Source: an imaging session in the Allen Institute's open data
# Some serotonin axons in motor cortex flash at licking, even without water

A thirsty mouse licks at a spout that is still too far away to give water. In the upper layers of its motor cortex, two things happen. A scattered minority of the serotonin axons that thread the tissue light up, although there is nothing to drink. And one cortical neuron, which barely notices the start of a rewarded lick bout, fires a large burst. In this experiment that neuron was wired to the spout's motor, so the failed lick pulled the spout in.

The session belongs to a study of how mice learn to control single neurons, but this mouse showed little sign of learning. It shows instead how a patch of cortex and its serotonin supply divide up the act of licking. Both nearly ignored the tone that began each trial and the arrival of the spout. Both followed the mouth. All measurements below come from 23 minutes of task, and a short rest before it, in one animal.

## The circuit and the experiment

Layer 2/3 of motor cortex combines input from sensory cortex and thalamus and passes the result to other cortical areas and to the deeper cells that command movement. It also receives thin, wandering axons from serotonin neurons in the raphe nuclei of the brainstem. Other work shows that those neurons fall into many molecular types, and that different groups project to different parts of the brain (Ren et al., eLife, 2019). Recordings in the raphe therefore leave open what message reaches any one piece of cortex.

Here sender and receiver were imaged together, 195 µm deep in a 500 µm square of primary motor cortex, 19 times a second. The mouse was a seven-month-old male, head-fixed in a tube, with no wheel to run on. Its cortical neurons, presumably mostly pyramidal cells, carried the red calcium indicator jRGECO1a, and 192 were active enough to study. Its serotonin neurons carried a green, axon-targeted indicator, jGCaMP8s, from a virus aimed at the dorsal raphe. Responses are given as percentage changes in fluorescence, with standard errors.

Each trial began with a tone and the spout about 6 mm back. The brightness of one cell, the conditioned neuron, set how fast the spout advanced through nine steps. If it arrived within ten seconds, the next lick released water. It did so on all 105 completed trials. A trial ended only once the cell had fallen briefly quiet.

The mouse's timing was poor, which proved useful. After the spout arrived, it waited a median of 2.5 seconds before licking, so arrival and drinking can be told apart. On 44 trials it also touched the spout too early, typically about three steps short. In 33 of these, no water followed for more than a second. These dry licks can be compared with 88 rewarded licks that began after a pause.

## A quarter of the serotonin axon stretches flash at licking

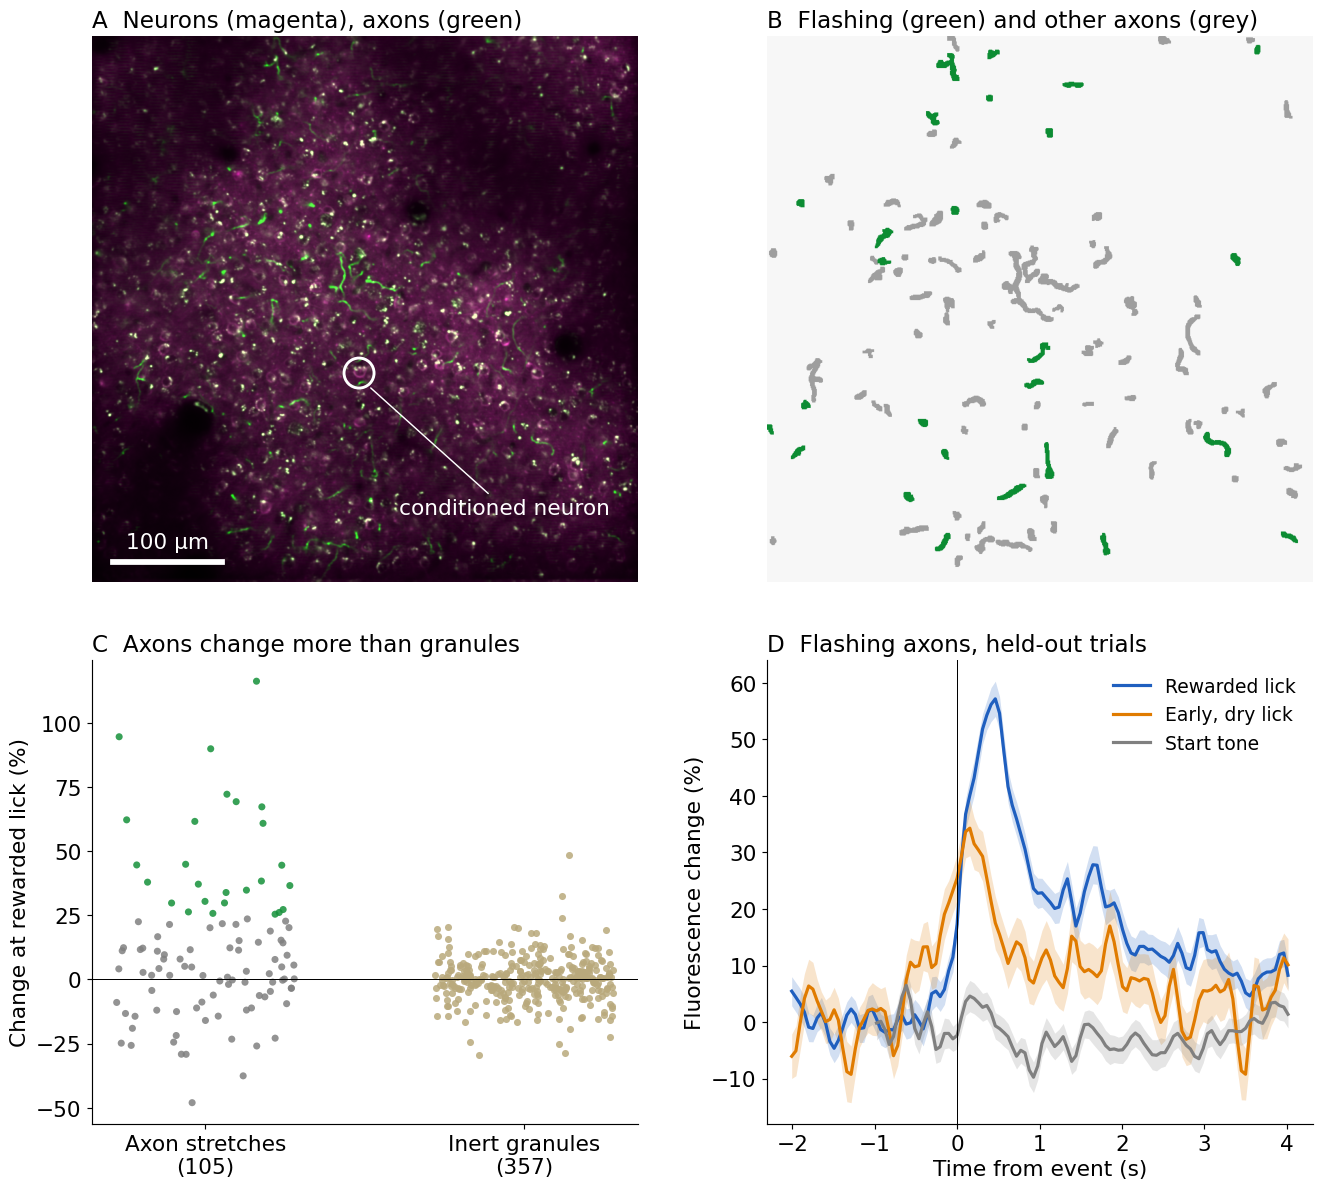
The serotonin fibres did not act as one. Of 105 measurable stretches of axon, between a third and a half brightened reliably in the 0.6 seconds after the rewarded lick and 10 to 15% dimmed, faint changes being hard to count. Twenty-six, a quarter of the total, brightened by more than 25%. These flashing stretches lay scattered across the field among less responsive ones (panel B). The large, bright cluster of branches at the centre was not among them.

On trials other than those used to pick them out, the flashing axons rose by 45 ± 2%, and they rose on 87 of 88 licks. Their signal peaked at 57% about half a second after contact and had halved by 0.8 seconds. A tail of about 19% lasted through the rest of the drink (panel D). In the other 79 stretches, rises and dips cancelled to an average of 1%. All the axons together gave about 10%, so a bulk measurement would have reported a weak signal where there was a strong one in a few fibres.

Licking jolts the brain, here by about 0.6 µm sideways, and a thin axon can brighten just by moving into focus. The tissue offers a control, in the form of granules that glow in both colours and are presumably inert pigment. Of 357 granules, only 3 brightened and 6 dimmed reliably (panel C). Discounting the measurable movement reduced the axons' flash from 45% to 34%, and leakage from the red neurons was negligible. Most of the flash is therefore probably calcium entry. Its exact size is less sure, because each axon's light was estimated indirectly, from patches that also held other tissue. The dimming may be real too, as it averaged 23% between 1 and 2.5 seconds after contact, well after the main jolt.

The likely mechanism is that the fibres come from different raphe neurons, only some of which are driven at licking. Distant flashing stretches were slightly correlated even between lick bouts (about 0.02, against under 0.005 with the other stretches). They could be branches of very few parent cells, so a quarter of the stretches need not mean a quarter of serotonin neurons.

## Early fibres flash without water, while late ones favour the drink

Serotonin neurons in the dorsal raphe are known to fire steadily while a mouse waits for sugar water and to burst when it comes. Omitting the reward removes the burst (Li et al., Nature Communications, 2016). Here an earned reward was never withheld, so dry licks offer only a loose parallel.

As a group, the flashing axons rose at dry licks by 24 ± 3%, about half the rewarded response, and most of this remained with brain movement discounted. The rise began before the tongue touched the spout. Across stretches, dry and rewarded responses correlated at 0.81.

That average hides a difference between fibres. About two-thirds of the flashing stretches were already well into their rise at a rewarded contact. Between 0.3 and 1 second after contact, these early fibres stood 34 ± 3% above baseline with water and 16 ± 4% without. The remaining third started later and reached 44 ± 3% with water but only 6 ± 3% without. The late fibres may respond to water itself, but the mouse also licked more when it drank, making 5.4 contacts in the first 0.6 seconds against 2.1. The longest dry bouts raised them by 20%, so licking probably explains part of the gap.

The flashing axons showed no clear signal of waiting or good news. The tone changed them by 1 ± 2%. The spout's arrival, which guaranteed water, changed them by −5 ± 3%. While the mouse sat with the spout in reach, they were no brighter than at the start of the trial (−4 ± 2%). The dimming stretches, however, were 9 ± 2% brighter during this wait. That could be the raphe's steady waiting signal, or just slow recovery from the last drink.

The early fibres thus seem to report an attempt to drink. A subgroup of raphe serotonin neurons in cats is strongly active during licking, chewing and grooming (Fornal et al., Brain Research, 1996), and a similar group may supply this cortex. That is a guess. A brief expectation of water accompanying every lick would fit too. If calcium entry means release, a synapse beside an early fibre receives serotonin after failed attempts as well as successful ones. The late fibres are the better candidates for a signal of success.

## The conditioned neuron fires for the lick that comes too early

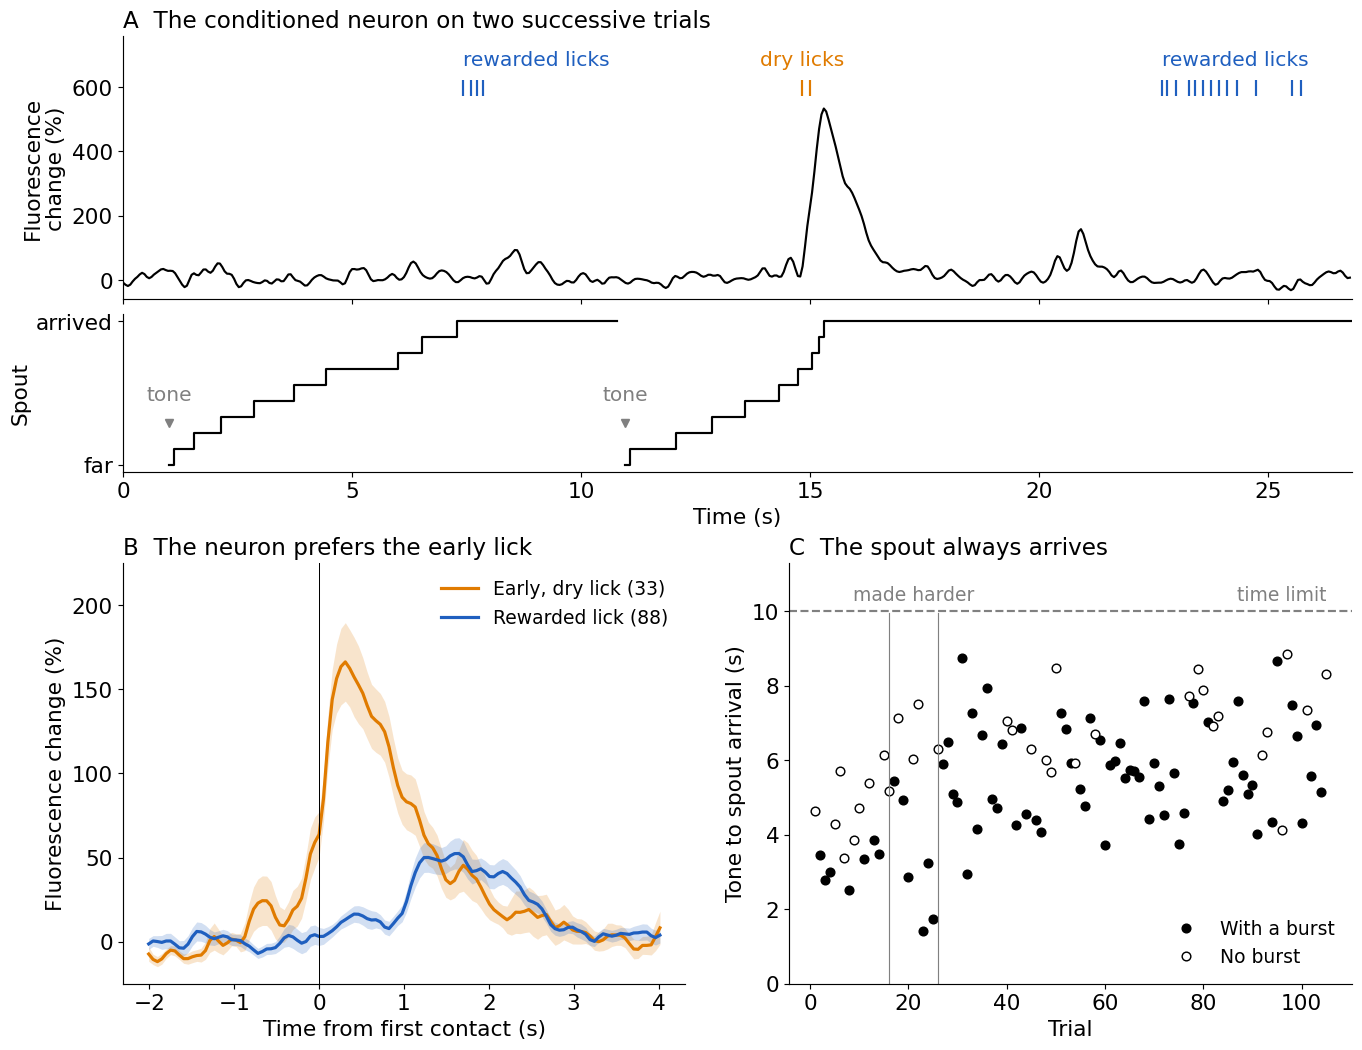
The conditioned neuron rose by 136 ± 16% in the 0.8 seconds after a dry lick and by only 10 ± 4% after a rewarded one (panel B). In that window it produced a burst, meaning at least a doubling of its fluorescence, on 26 of 33 dry licks and 8 of 88 rewarded licks. Its dry-lick response was the second largest of the 192 neurons. During drinking it became active after a second's delay, rising by about 40% on average and bursting in about half of the drinks.

Because the neuron drove the motor, its preference closed a loop through the animal's body. The mouse reached, the cell burst, and the spout rushed in. Panel A shows an especially large example. At the final task setting, the spout arrived a median of 0.6 seconds after an early lick. From the same position on trials without one, it needed 2.1 seconds.

The order of events suggests that the movement came first. The jolt of the brain began about 0.4 seconds before the first dry contact, probably as the tongue made a first attempt and fell short. The burst began a median of 0.07 seconds before contact. Of the 79 bursts that began during the spout's approach, 43 had no contact near them. Yet these also came with a jolt, about two-thirds the usual size, and with a 16% rise in the flashing serotonin axons. Many were probably licks into the air, although no video was available to confirm this.

The cell could signal either a long reach or the absence of water, and the evidence leans towards the reach. It responded more when the spout was farther away, though the relation was weak (rank correlation 0.33 across 44 early licks). And when the mouse resumed licking the nearby spout after drinking, with no new water on offer, the cell's already raised activity hardly changed (4 ± 10% over 46 bouts). Its late bursts during drinking are not explained by spout distance, however, and might mark the drop running out. A frontal part of mouse motor cortex is known to be needed for the corrections the tongue makes when it misses a target (Bollu et al., Nature, 2021). This neuron may take part in such corrections or receive sensation from the stretched tongue.

## The neuron was under little pressure to learn

In other mice on this task, the conditioned neuron's activity roughly doubles within 40 trials ("Functional reorganization of motor cortex connectivity during learning", bioRxiv, 2026). This one showed no comparable lasting change. Its mean activity in the four seconds after the tone was 22% above baseline in the first 15 trials and 19% in the last 80. It burst 7.7 times a minute during the task and 7.3 times a minute in two minutes of rest beforehand, a rough baseline whose second half included three aborted trial starts. Early licks did not multiply either: they occurred on 14, 15 and 15 trials in successive thirds of the session.

There was a hint of adjustment. The task was made harder near trials 16 and 26, cutting the spout's speed for a given brightness by 45% in all. Activity averaged over the whole approach went from 18% to 61% between the two changes, then settled at 27%. That net gain was large compared with most other neurons, but within this cell's trial-to-trial variation. The approach slowed from a median of 3.9 to 5.9 seconds and did not recover (panel C).

A likely reason is that the neuron did not need to do anything. The threshold for moving the spout lay just below the cell's resting brightness, so the spout crept forward even when the cell was quiet. On 32 of 105 trials it arrived without any burst. Bursts supplied only 41% of the signal that drove the motor.

Nor did the early-lick shortcut pay. The mouse usually stopped after about two dry contacts and left the newly arrived spout untouched. Water came a median of 8.7 seconds after the tone on trials with an early lick and 8.4 seconds on trials without. Every trial was rewarded, and the timing of the reward followed the spout's arrival only loosely (rank correlation 0.34), which left reinforcement little to work with. The mouse's earlier training is unknown, so the early lick might be a habit from previous days.

## Drinking excites or suppresses four-fifths of the active neurons

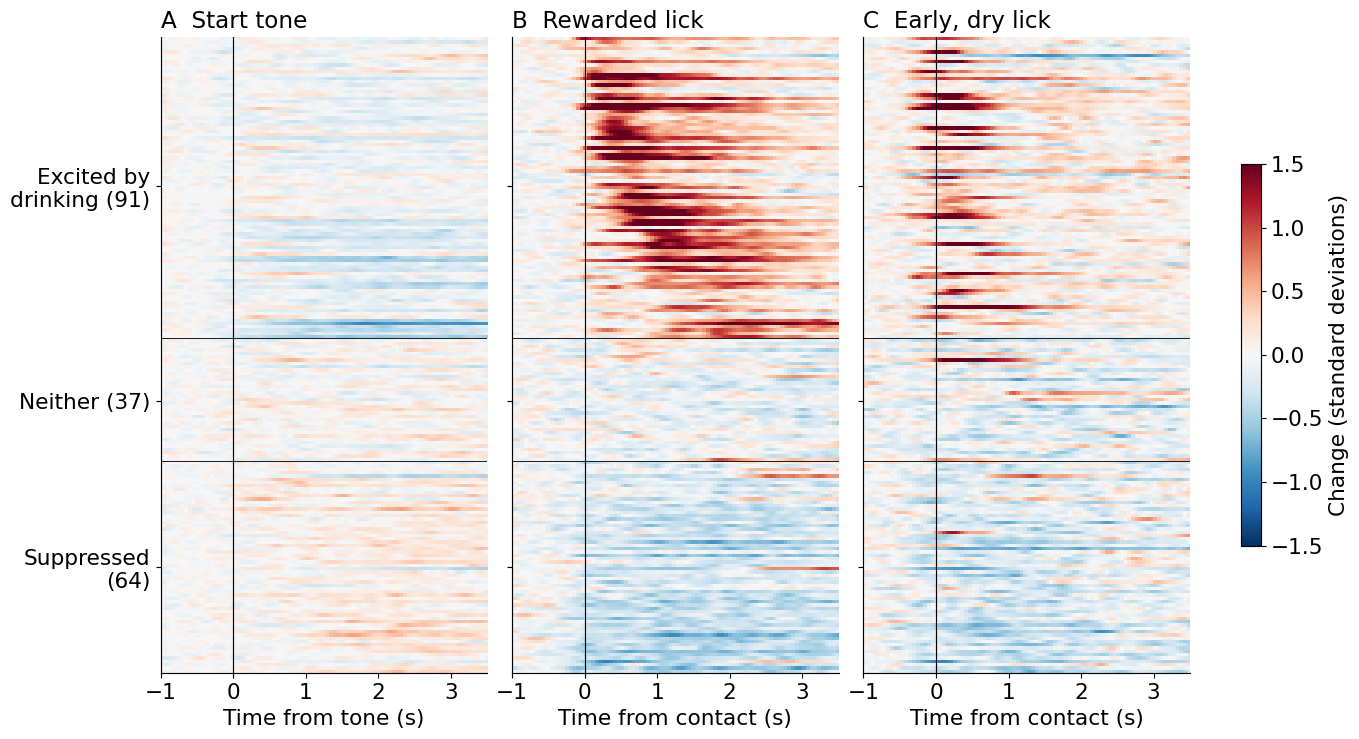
The surrounding circuit had the same priorities as its serotonin input. Each row of the figure is one neuron, in the same order in all three panels. The tone excited 3 of 192 neurons and suppressed 5. The spout's arrival, on trials without nearby licking, excited 2. Drinking excited 91 (47%) and suppressed another 64 (33%).

The excited cells took turns. Thirty peaked within half a second of the first contact, 30 in the next half second, and 31 later still. The order repeated between separate halves of the trials (rank correlation 0.69). The slow indicator blurs such timing, but the late cells visibly start late as well as peaking late. The sequence may follow the stages of a drink, from fast opening licks through slower lapping to swallowing.

The suppressed cells fell by a modest 12% on average. They had already dropped by 5% between 0.3 and 0.1 seconds before contact, ahead of any water, and they also fell after dry licks. They seem to be active while the mouse waits and to be turned down as it acts. Local inhibition recruited by the lick command could do this, as could the loss of an input that sustains waiting. Since the fall began before the serotonin flash had properly started, the flash is unlikely to be its trigger.

Background glow and measurable movement account for little of this. The number of excited neurons fell by no more than about a tenth when the surrounding glow was fully removed or brain movement was discounted. The suppression was also present in uncorrected fluorescence.

## Dry and rewarded licks recruit partly different cells

The conditioned neuron was not alone in its preference. Dry licks excited 32 neurons, of which 24 also responded at the start of rewarded licking. Thirteen, including the conditioned neuron, responded reliably more to the dry lick, and 31 preferred the rewarded one. Neither group was clustered in the field.

Even without the conditioned neuron, the population identified the kind of lick with 95% accuracy in the first 0.2 seconds after contact, on held-out trials where chance was 50%. It would be tempting to call this a code for success and failure. But accuracy was already 83% just before contact, when no water could yet have been sensed and the jolt of the brain alone told the licks apart equally well. A second earlier it was at chance.

At least part of the distinction therefore concerns the movement, or an earlier unrecorded miss. A plausible arrangement is a shared core of cells for licking, plus cells that depend on how far the tongue must go and what it meets. Tongue and jaw motor cortex is known to encode the direction of a lick (Mayrhofer et al., Neuron, 2019), though this patch need not lie in that area. Whether the cells that preferred rewarded licks respond to water itself or to sustained licking cannot be settled here.

## The cortical pattern holds, while the serotonin flash may fade

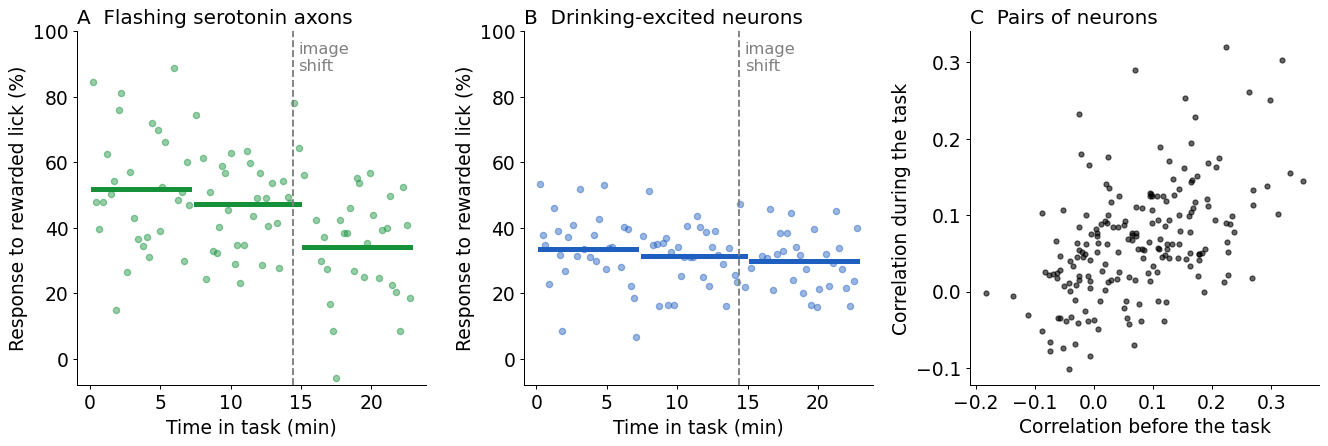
Between the first and last thirds of the session, the mean response of the drinking-excited neurons slipped from 34% to 30% (panel B). Licking declined too, from 10.3 to 8.3 contacts per reward. The same cells kept the same roles: early and late response patterns correlated at 0.88.

The serotonin flash fell further, from 52% through 47% to 34% (panel A). Waning thirst would be a natural cause. However, the image shifted slightly and the green background dropped at about 14 minutes, and there was no reliable decline before then. Thin axons are more sensitive to such a shift than cell bodies, so the fading may be optical.

Some of the cortical organisation was present before the first trial. Twenty cells were also followed during the two minutes of rest. Pairs that fluctuated together at rest tended to do so in the task, with a correlation of 0.50 across 190 pairs (panel C). The resemblance survived removal of the fluctuation common to all the cells, and also removal of the drinking periods. Shared inputs and standing local connections probably impose these partnerships, though unobserved mouth movements at rest could contribute.

Taken together, the session suggests a circuit already organised around licking, with some serotonin fibres timed to the attempt and others to the drink that follows. The interface tapped one member of that circuit, and the spout moved fastest when the mouse reached for it.

